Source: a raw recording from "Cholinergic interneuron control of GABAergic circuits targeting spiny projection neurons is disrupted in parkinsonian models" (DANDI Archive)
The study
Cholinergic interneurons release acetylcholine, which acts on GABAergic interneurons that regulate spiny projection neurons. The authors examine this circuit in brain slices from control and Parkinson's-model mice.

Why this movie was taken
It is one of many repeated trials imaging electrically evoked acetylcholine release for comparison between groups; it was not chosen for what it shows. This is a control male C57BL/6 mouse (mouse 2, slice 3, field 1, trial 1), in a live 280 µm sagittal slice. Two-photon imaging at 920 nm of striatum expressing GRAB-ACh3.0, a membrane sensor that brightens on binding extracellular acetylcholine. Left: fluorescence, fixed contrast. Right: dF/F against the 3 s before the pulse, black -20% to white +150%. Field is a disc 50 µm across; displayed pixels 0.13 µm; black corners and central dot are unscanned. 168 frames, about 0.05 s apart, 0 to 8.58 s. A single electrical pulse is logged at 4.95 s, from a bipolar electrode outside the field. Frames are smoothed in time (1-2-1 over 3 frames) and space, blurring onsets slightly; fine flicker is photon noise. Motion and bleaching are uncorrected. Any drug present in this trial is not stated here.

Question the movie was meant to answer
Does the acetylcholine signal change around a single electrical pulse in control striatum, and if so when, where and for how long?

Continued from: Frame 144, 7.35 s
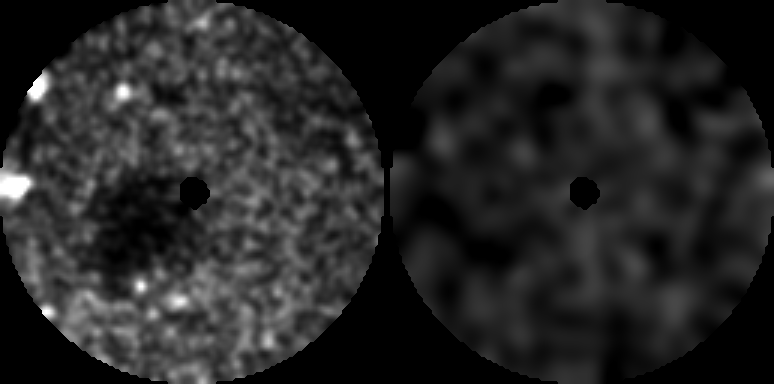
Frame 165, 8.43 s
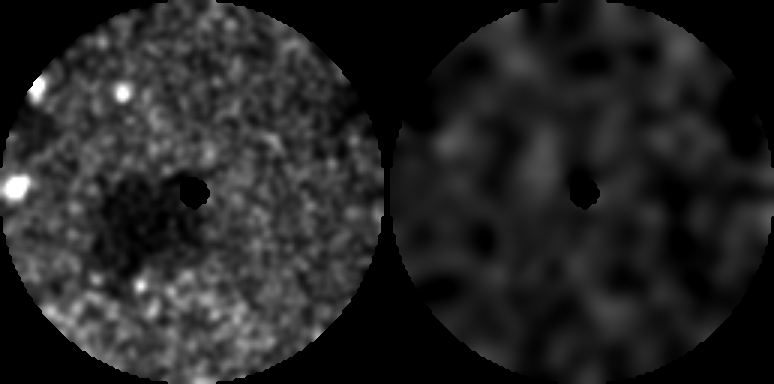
The striatum stays near its acetylcholine baseline 2.4-3.5 s after the pulse, with no late release. Raised dF/F patches, such as the band beyond the scan centre at 8.07 s and the one beside it at 8.43 s, occupy different places in successive views and resemble the flicker before the pulse. Long-lasting acetylcholine, or a late rebound in cholinergic firing, should lift the neuropil more evenly and persist, as the evoked release did for about half a second.

The neuropil average now lies about 2% below reference, with brief swings between 1% above and 4% below. A sustained drop in tonic acetylcholine would look like this, but so would continued bleaching, which fits the slow decline already present before the pulse and is the simpler reading.

The punctum on the probable soma's border is weak at 7.71 s and bright again by 7.91 s, and the rod-like process returns at 7.91-8.22 s before fading. The soma stays in place, so these are small changes at the level of noise or focus.

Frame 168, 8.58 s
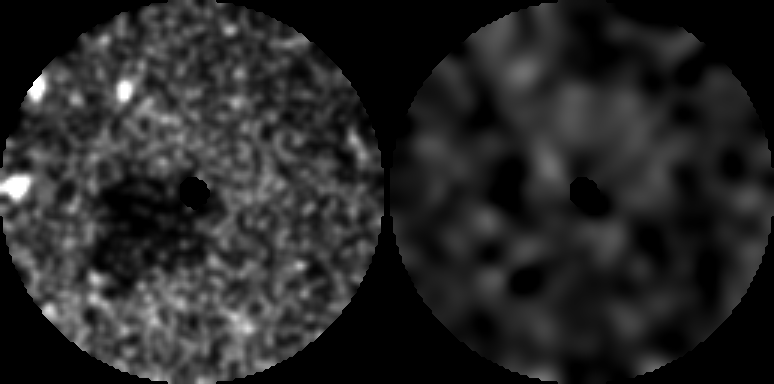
The striatum ends the recording near its acetylcholine baseline, 3.5-3.6 s after the pulse. A faint arc of raised dF/F, beginning beside the probable soma at 8.43 s, spreads through the neuropil beyond the scan centre by 8.53 s and is still there at 8.58 s. A late spontaneous release from cholinergic axons is conceivable, but the lift covers only part of the field, barely exceeds the strongest chance patches before the pulse, and cannot be followed into its decay because the recording stops.

Noise or slight focus movement is at least as likely. The punctum on the probable soma's border dims strongly by 8.53 s, while the tissue as a whole moves sideways by less than 0.1 µm and the soma keeps its size. The final frame is also grainier, probably because it has no later frame to be smoothed with.

The evoked response is therefore the one clear acetylcholine event of this trial: a single pulse gave a brief, field-wide release that the tissue cleared in about 0.6 s, with no second release that can be established.

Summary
Striatal cholinergic interneurons release acetylcholine from densely branched axons, and acetylcholinesterase clears it quickly. GRAB-ACh3.0 on neuropil membranes brightens when acetylcholine binds. From 0 to 4.9 s the striatum showed no shared release, only short-lived local flicker. Fluorescence sank from about 8% above the pre-pulse reference to about 2% by 1.2 s and then drifted slowly, probably from bleaching. Unsynchronised pacemaking with rapid clearance would explain the quiet, though spiking was not visible.

At the 4.95 s pulse the neuropil brightened almost everywhere. Its average was 7-8% at 4.93 s (a frame scanned across the pulse), about 16% at 5.03 s, half of that by 5.24 s and back at baseline from about 5.55 s. The soma interior gained about a tenth as much fluorescence, as expected of an extracellular signal. No undershoot or second release followed. A faint arc of raised dF/F at 8.43-8.58 s is no clearer than chance patches. The dark gap, probably a soma, and the brightest puncta stayed in place.

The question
Yes. In this control trial one pulse evoked a clear acetylcholine signal. When: it began within tens of milliseconds of the pulse and peaked by about 0.1 s (4.98-5.03 s). Where: across nearly the whole neuropil, 11-23% in most sectors and weakest, 7-8%, at the field edge beyond the soma; single release sites were not resolved. How long: half was lost about 0.2 s after the peak, with a decay time constant near 0.25 s, and it ended about 0.6 s after the pulse. The peak is about twelve times the frame-to-frame scatter of the average, though easily missed by eye on the wide display scale. A neighbouring field of the same slice gave a similar peak (about 15%), while two recordings from another control mouse reached 65-75% with similar timing. Amplitude therefore varies widely among control recordings. Axon recruitment, sensor level and an undisclosed drug could each contribute, and one trial cannot separate them.

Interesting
1. The signal falls with a time constant near 0.25 s, faster than the 0.9-3.7 s recovery reported for this sensor in other slices [PMC9363114]. Acetylcholinesterase probably sets much of this pace. Confidence is moderate. Inhibiting the enzyme should lengthen the decay, as seen elsewhere in striatum [PMC13449880]; a muscarinic antagonist that blocks the sensor should abolish the signal.

2. No dip below baseline followed the response. The axons may have been driven without a firing pause, or tonic acetylcholine may be too low, or the sensor too slow, to show one. Confidence is low. Recording a cholinergic interneuron during imaging would test this.

3. A beaded streak several microns long lies beside the inner punctum, on the soma's side of the field, and persists in the same place throughout. It is probably a labelled neurite. Confidence is moderate that it is a real structure and low for its type. A z-stack and choline acetyltransferase staining could show whether it is a cholinergic axon.

